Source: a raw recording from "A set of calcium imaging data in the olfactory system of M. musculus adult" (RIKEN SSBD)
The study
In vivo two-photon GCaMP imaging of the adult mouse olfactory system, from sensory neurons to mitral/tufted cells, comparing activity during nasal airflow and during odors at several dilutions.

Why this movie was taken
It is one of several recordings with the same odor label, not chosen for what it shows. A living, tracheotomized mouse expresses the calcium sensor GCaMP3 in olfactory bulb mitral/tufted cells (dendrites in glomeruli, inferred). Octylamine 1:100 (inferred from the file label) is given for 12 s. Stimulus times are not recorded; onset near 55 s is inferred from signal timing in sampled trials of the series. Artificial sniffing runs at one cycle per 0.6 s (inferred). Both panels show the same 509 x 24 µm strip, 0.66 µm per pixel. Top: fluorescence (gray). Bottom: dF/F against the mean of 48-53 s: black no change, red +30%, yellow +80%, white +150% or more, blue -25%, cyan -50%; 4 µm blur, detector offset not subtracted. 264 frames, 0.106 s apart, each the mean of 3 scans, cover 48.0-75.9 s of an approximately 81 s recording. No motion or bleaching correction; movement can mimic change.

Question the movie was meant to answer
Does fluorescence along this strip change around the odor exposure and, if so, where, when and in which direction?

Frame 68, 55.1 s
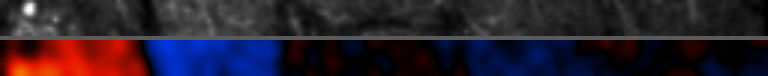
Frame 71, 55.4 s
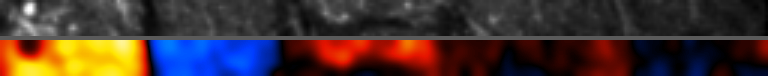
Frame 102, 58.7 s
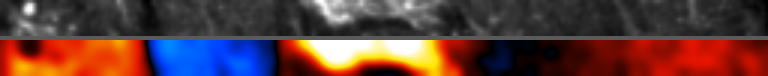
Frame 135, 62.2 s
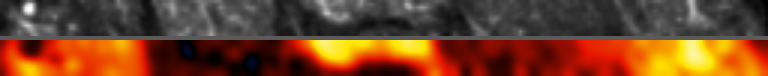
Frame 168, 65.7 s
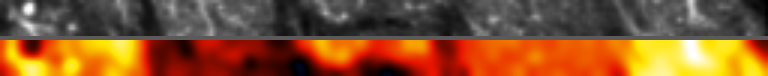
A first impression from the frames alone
One probable glomerulus is suppressed at odor onset, recovers above baseline during the odor, and is suppressed again at odor-off. Seen: tufts fall from 55.1 s to about -30%, cross baseline near 61 s, stand 10-15% above it at 63-66 s, then drop below it within about 1 s at 67 s and stay down to the end. The flat pre-odor mean and the notes' three repeats argue against drift. Inference: monotonic inhibition by odor does not give suppression at both edges with excitation between. The territory could receive weak slow excitation plus inhibition that outlasts it, could have an inverse-agonist or antagonist action of octylamine on its receptor, or could respond to concentration change rather than level. Inhibition from the second group alone does not fit, because the late suppression persists as that group goes quiet.

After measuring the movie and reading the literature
Airflow-driven glomerulus dims, recovers, then dims again
In a mouse's smell centre, one patch of nerve-cell branches that pulses with each artificial sniff goes dim and stops pulsing when octylamine arrives, brightens again during the odor, and falls below its starting level, with only a weak and late pulse, when the odor ends; this was seen in 4 of 4 recordings of the same patch, and the cause is untested.

The strip crosses several probable glomeruli of mitral/tufted dendrites. Before odor the brightest pulses at 1.67 Hz, the artificial sniff rate, by about 14% of its mean, so it is driven by airflow or something locked to it.

The first reader's observation is confirmed in 4 of 4 trials of this one territory. In the main movie it falls to -0.44, crosses baseline near 61 s, stands at +0.20 at 63-66 s, then drops around 67.3 s to -0.19 and stays below baseline. Block noise is 0.02-0.03, and aligned traces correlate at 0.95-0.99. Two limits: in movie 15 the late suppression nearly vanishes at 15-17 s after onset, and a measure resistant to scattered light exceeds baseline in only 2 of 4 trials, though it recovers strongly and drops after offset in all four. Motion cannot make the sequence, but shifts reach about 1.3 um late in movies 12 and 13.

The rhythm follows the mean. It vanishes in the trough, returns late in odor, and is 12-27% of its former size after offset. Relative to the third group its phase moves from about +19 to -76 to -92 degrees by the end, in 4 of 4. The third group keeps pulsing, so the pump had not stopped.

What causes this is untested: there is no air-only trial and no sensory-axon recording. I favour a fast onset suppression, a slow excitation ending with the odor, and a depressed airflow response afterwards. I first thought one suppression lasted throughout and was masked. That model predicts held-out trials with R2 0.59-0.69, but decaying suppression plus accumulating depression does better, 0.73-0.79, and models without the slow ramp reach 0.61-0.73. The fits therefore do not single out a mechanism, and sensory fatigue is at least as likely as persisting inhibition for the late phase.

The reader's slow excitation plus outlasting inhibition is one surviving option. The second group alone is a poor explanation, since its rebound brings no dip, although it may help at onset. The first and fourth groups stay active after offset and could inhibit this one.

The nearest paper opened, PMC8474650, reports mitral/tufted glomeruli with slow rises, suppression, off responses and polarity reversals across pulses. PMC8059884 reports slow and suppressed glutamate input. What remains is this within-pulse sequence and the weak, late airflow rhythm that follows, in one territory. The inferred source paper (Iwata 2017) was not readable and may plot it.

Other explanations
Each is a full account unless stated.

a) One suppression lasting through the odor and uncovered at offset. For: fitted during and post steps are alike (-0.32, -0.37). Against: fits worse than decaying suppression plus fatigue in 4 of 4; ramp-subtracted residual is not flat (-0.42 to -0.21 in movie 14). A sub-case of the general form; about 15% overall.

b) Receptor inhibition (inverse agonism or antagonism of airflow drive) alone. For: immediate loss of airflow rhythm. Against: recovery during the odor and a second drop at its removal need another component. About 12%.

c) Response to concentration change. For: decaying onset plus a post step fits without a ramp (0.61-0.73). Against: opposite concentration steps both suppress, and late suppression persists to the end in 3 of 4 (partial recovery in movie 15). About 10%.

d) Inhibition from the second group alone. Against: its rebound 14.3-15.2 s after onset (+0.8 to +1.2) brings no extra dip in 4 of 4; held-out R2 0.21. However, by a 5-frame criterion it departs in the same frame as the territory in movies 12 and 14 and later only in 13, so it may contribute to the onset drop; adding it to the step and ramp model raises R2 in 3 of 4. Under 5% alone.

e) Valve or flow change. Against: the third group keeps its rhythm in the trough (0.07-0.11 versus 0.10) and the first group's rises. Not excluded without air-only switching. About 10%.

f) Motion, focus, bleaching, haze as the whole cause. Against: 4 repeats, opposite neighbours, and fine structure dims as well. Haze may contribute to the above-baseline phase in movies 12 and 13. Under 3%.

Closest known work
Nearest, opened: PMC8474650 (Storace & Cohen 2021; passages read). Two-photon mitral/tufted glomeruli, 62/500 complex: on-and-off (28), slow rise to the first pulse then suppression to later pulses (18), off response (2), off-activity then suppression (2), pure suppression (9); not seen in input glomeruli apart from two suppressed of 103. Same: slow-rise and suppressed components in mitral/tufted glomeruli. Left as new: the sequence within one 12 s pulse, and the weaker, later airflow rhythm after it; neither was seen in the passages read.

PMC8059884 (opened in passages): glutamate input with facilitating rises, 7.2% suppressed, 3.5% biphasic; mitral/tufted suppression usually accompanied by reduced glutamate. Differs: 2-4 s odors, no triphasic pattern seen. It favours reduced input over lateral inhibition.

PMC6597857 (passages): suppression of mitral/tufted activity, including by clean air. No such sequence seen.

PMC11908152 (passages): suppressed-to-excited across concentrations, with inhibitory model. Differs: not over time.

PMC7335155 (passages) and Inagaki 2020 (citation only): inhibition or antagonism in sensory neurons.

PMC13116878 (passages): airflow-driven basal glomerular activity.

PMC4585128 (find-words only): habituation after 30 s odor, attributed in title to reduced peripheral input; relevant to fatigue. No undershoot seen.

PMC13646270 (passage): inhibitory responses rare. Economo 2016: citation only.

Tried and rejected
Against my first reading: lasting step plus ramp (R2 0.59-0.69) lost to decaying suppression plus accumulating depression (0.73-0.79); ramp-free models reached 0.61-0.73. Fatigue with an undecayed odor step gave 0.55-0.72. Time constants were chosen, not fitted.

Rejected as sole causes: drift or bleaching; pump stop at odor-off; first, second or fourth group alone or together (R2 -0.03, 0.21, 0.00, 0.21); odor-limited pulse plus ramp (0.28); ramp alone (0.22-0.24); steps alone (0.05-0.13, negative in one).

Haze as source of the late rhythm: not supported, it persists in local contrast in 4 of 4.

Processing: no projection in depth; 3-scan averaging gives about 5.7 frames per sniff, enough for the rhythm and unable to create second-long steps. The excerpt ends at 75.9 s, so recovery is unseen. The dF/F panel only rescales; results are from the gray panel. A check failed (syntax) and was rerun as 23; checks smooth over 6 frames (0.6 s), blurring onset order.

